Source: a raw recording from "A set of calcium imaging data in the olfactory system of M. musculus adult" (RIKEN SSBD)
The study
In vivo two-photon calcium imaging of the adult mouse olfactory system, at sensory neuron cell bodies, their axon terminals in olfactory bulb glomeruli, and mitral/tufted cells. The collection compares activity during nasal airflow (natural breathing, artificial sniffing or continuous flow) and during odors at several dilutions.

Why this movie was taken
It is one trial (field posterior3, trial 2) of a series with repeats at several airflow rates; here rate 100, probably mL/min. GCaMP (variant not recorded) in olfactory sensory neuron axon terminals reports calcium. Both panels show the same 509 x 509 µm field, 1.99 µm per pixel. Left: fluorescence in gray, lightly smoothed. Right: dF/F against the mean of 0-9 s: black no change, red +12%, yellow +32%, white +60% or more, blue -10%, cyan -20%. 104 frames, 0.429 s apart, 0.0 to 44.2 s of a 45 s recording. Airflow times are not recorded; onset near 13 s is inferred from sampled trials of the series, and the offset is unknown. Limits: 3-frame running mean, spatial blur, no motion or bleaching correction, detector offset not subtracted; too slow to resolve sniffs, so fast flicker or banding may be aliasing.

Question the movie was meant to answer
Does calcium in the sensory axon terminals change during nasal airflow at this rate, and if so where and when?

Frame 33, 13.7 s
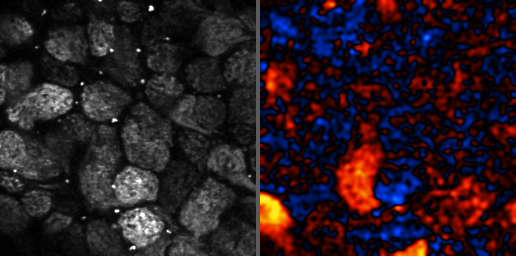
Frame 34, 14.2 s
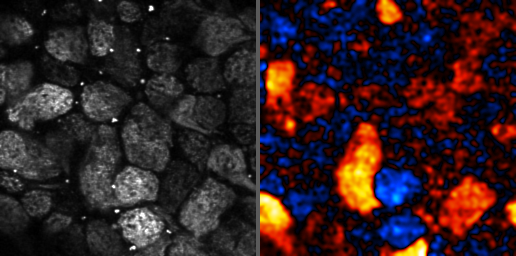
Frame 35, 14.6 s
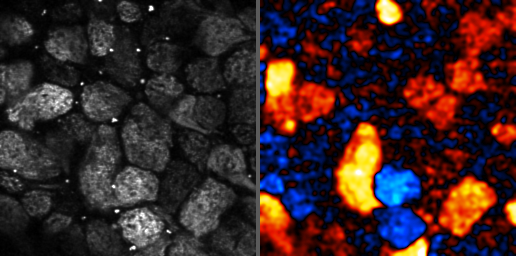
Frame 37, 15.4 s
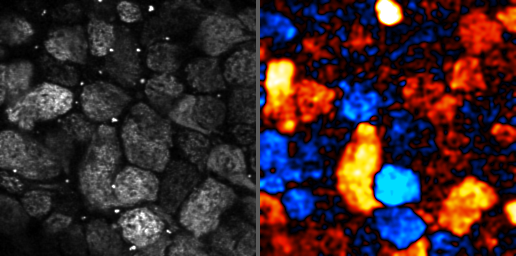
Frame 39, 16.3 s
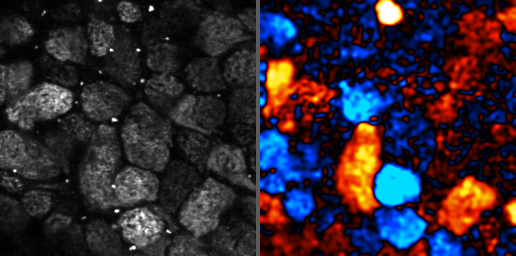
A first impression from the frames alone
Airflow lowers terminal calcium in whole glomeruli that touch a strongly excited one. Seen: the long dim glomerulus rises to about 33% while the bright round one falls within its own outline to about -30% in raw fluorescence, below the dF/F floor. The glomerulus touching the other end of the long dim one reaches about -19%. Seams do not fall in parallel. Known: sensory neurons fire at rest, and GABA-B/D2 inhibition can limit terminal calcium. Inference: a fall this large needs substantial calcium entry at rest, then either receptor-level loss of spikes or presynaptic inhibition. That the two deepest losses both abut the long dim glomerulus suggests possible lateral inhibition. The large central neighbour also touches it and barely falls, so the contact may be chance.

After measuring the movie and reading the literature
Airflow lowers resting calcium in certain glomeruli
When air flows through the mouse nose, the nerve endings in some olfactory glomeruli reliably lose up to about a third of their resting calcium-sensor fluorescence, and in the two flagged glomeruli the loss does not grow when the excited glomerulus beside them responds more.

What could not be tested comes first: there are no cell bodies, blockers, calcium-insensitive label, no-flow trial or second field here, so the mechanism is inference. Each rate other than 100 has one opened trial, and trial order is unknown.

What is seen is firm. In the main movie the bright round glomerulus loses 35% and the one above the long dim glomerulus 29%, while the long dim one gains 30%. Every measured pixel of the two falls. Across the field, 8 of 26 ROIs fall by more than 3 SD and 10% in 6 of 6 movies, and 2 of 26 rise in all six. Neighbours move in opposite directions and recover; drift is small, background does not fall, and display corrections change size but not sign. Running means and slow scanning could blur onset but not make falls lasting over 10 s.

The neighbour-inhibition idea fails for the two glomeruli it was built on. The long dim one responds 7, 31, 54 and 50% at rates 50 to 300. The bright round one stays between -33 and -38%, and the upper one weakens from -36 to -11%. At rate 50 the long dim one gives a transient of about 44%, then sits at +0.6% while both neighbours are near -38%. Bleed-through does not explain the weakening, since far and near parts of the upper glomerulus weaken alike and the gap falls. Evidence the other way: the post-hoc contact test gives p=0.009, distance correlates over all ROIs at about 0.5, and 5 of 8 falling ROIs deepen with rate and correlate negatively with the long dim one. That leaves diffuse presynaptic inhibition open for those five.

I favour a loss of resting drive in particular receptor channels, with rate-dependent excitation superimposed in some. Later onset of the upper fall at higher rates, three ROIs crossing from fall to rise, and deeper falls in brighter glomeruli fit. Against a single rule: only 1 of 8 is flat, 2 weaken and 5 deepen; one dark ROI goes from a rise at low rates to -51 to -53% at high rates; and the early rise in the upper glomerulus is secure only at 300.

The source paper could not be read; the file name points to its Figure 1D. The nearest opened paper shows receptor-specific resting activity partly driven by airflow; another reports antagonism at sensory neurons and mainly intraglomerular GABA-B control. What is left as new, within what I read, is the repeatable airflow-induced fall and its varied dependence on rate.

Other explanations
1. Presynaptic lateral inhibition driven by LD: about 5%. For: post-hoc contact test of BR, UP and LC p=0.009; over all ROIs dF/F rises with distance from LD, rho about 0.5; 5 of 8 falling ROIs correlate negatively with LD over the six movies, r -0.44 to -0.74. Against: the two named neighbours do the reverse (BR r +0.63, UP r +0.92); LD is back at baseline at rate 50 during the full fall; LC barely falls; depth among falling ROIs is unrelated to distance (rho 0.01, n=12). Inhibition outlasting a transient and saturated could rescue BR, not UP.
2. Diffuse presynaptic inhibition (GABA-B or D2) from a wider excited pool such as TOP: about 25%. For: terminals only, falls spread over the field, 5 of 8 deepen as total excitation grows. Against: BR flat, UP and br185 weaken, many glomeruli unchanged. Not excluded; a mixture with the best explanation is possible.
3. Intraglomerular self-inhibition after a brief response: about 10%. UP has a small early rise at high rates; BR has none.
4. Light bleeding from LD masks UP's loss at high rate: about 2%. Tested: far, middle and near thirds of UP all weaken with rate (far -31.5 to -5.4%, near -36.0 to -11.6%), and the strip between UP and LD falls rather than rises.
5. Motion, focus, bleaching, blood or background: under 5%. Opposite signs side by side, recovery and repetition argue against; drift <=0.2 px in the main movie, up to 0.4 px at 300. No reference channel.
Remaining few per cent: unknown.

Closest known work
Nearest opened: PMC13116878 (passages). Same: stable glomerulus-specific resting activity in the bulb, partly from endogenous and airflow-evoked sensory spiking, so there is resting drive to lose. Differs: there, less airflow (nostril plug) lowers resting activity; here added flow lowers it in a subset. Left as new, in what I read: repeatable falls of terminal calcium under airflow with different rate dependence per glomerulus.
PMC7335155 (passages): OMP-GCaMP3 terminals and cell bodies, widespread odour antagonism; says GABA-B reduction of sensory input is largely intraglomerular (citing McGann 2005, not opened). Differs: odour mixtures.
PMC7378796 (passages): sensory terminals lock to sniffs; sustained falls in terminals not met in the passages.
PMC3027679 (passages): rat bulb output depends on nasal flow rate; different cells and method.
PMC9352350 (passages): odour maps of terminals; nothing on airflow falls in the passages.
PMC6131590: no match on presynaptic inhibition.
Not opened: Inagaki et al. 2020, widespread inhibition in sensory neurons in vivo, a reference in a check and by title the likely precedent. PMC7443284 and PMC3685425 were unavailable.

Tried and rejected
Rejected: drift, saturation, background and gamma/offset as cause of the falls; LD as driver of BR and UP; light bleeding from LD into UP.
Narrowed after the check: "already full at the lowest rate" holds for BR only, 1 of 8; "small rise before the fall" is secure at 300, marginal at 200. LD at 50 is not silent: it peaks near 44% then returns to baseline.
Averaging and excerpting: the 3-frame running mean can smear onset by about one frame and the 2.3 Hz scan can alias sniffs, but neither creates a fall lasting over 10 s; the movie is a single plane with no projection described in the record. Gamma, 8-bit depth, clipping and unknown offset affect size, not sign.
Weak points: hand ROIs, one LD, distances to ROI centres, trial order unknown, so rate and session time could be confounded. Halo around other excited glomeruli: dim178 beside RT rises with it, BL beside LL is near zero, TL near LL falls, G3 near TOP moves from fall to rise: no consistent rule.

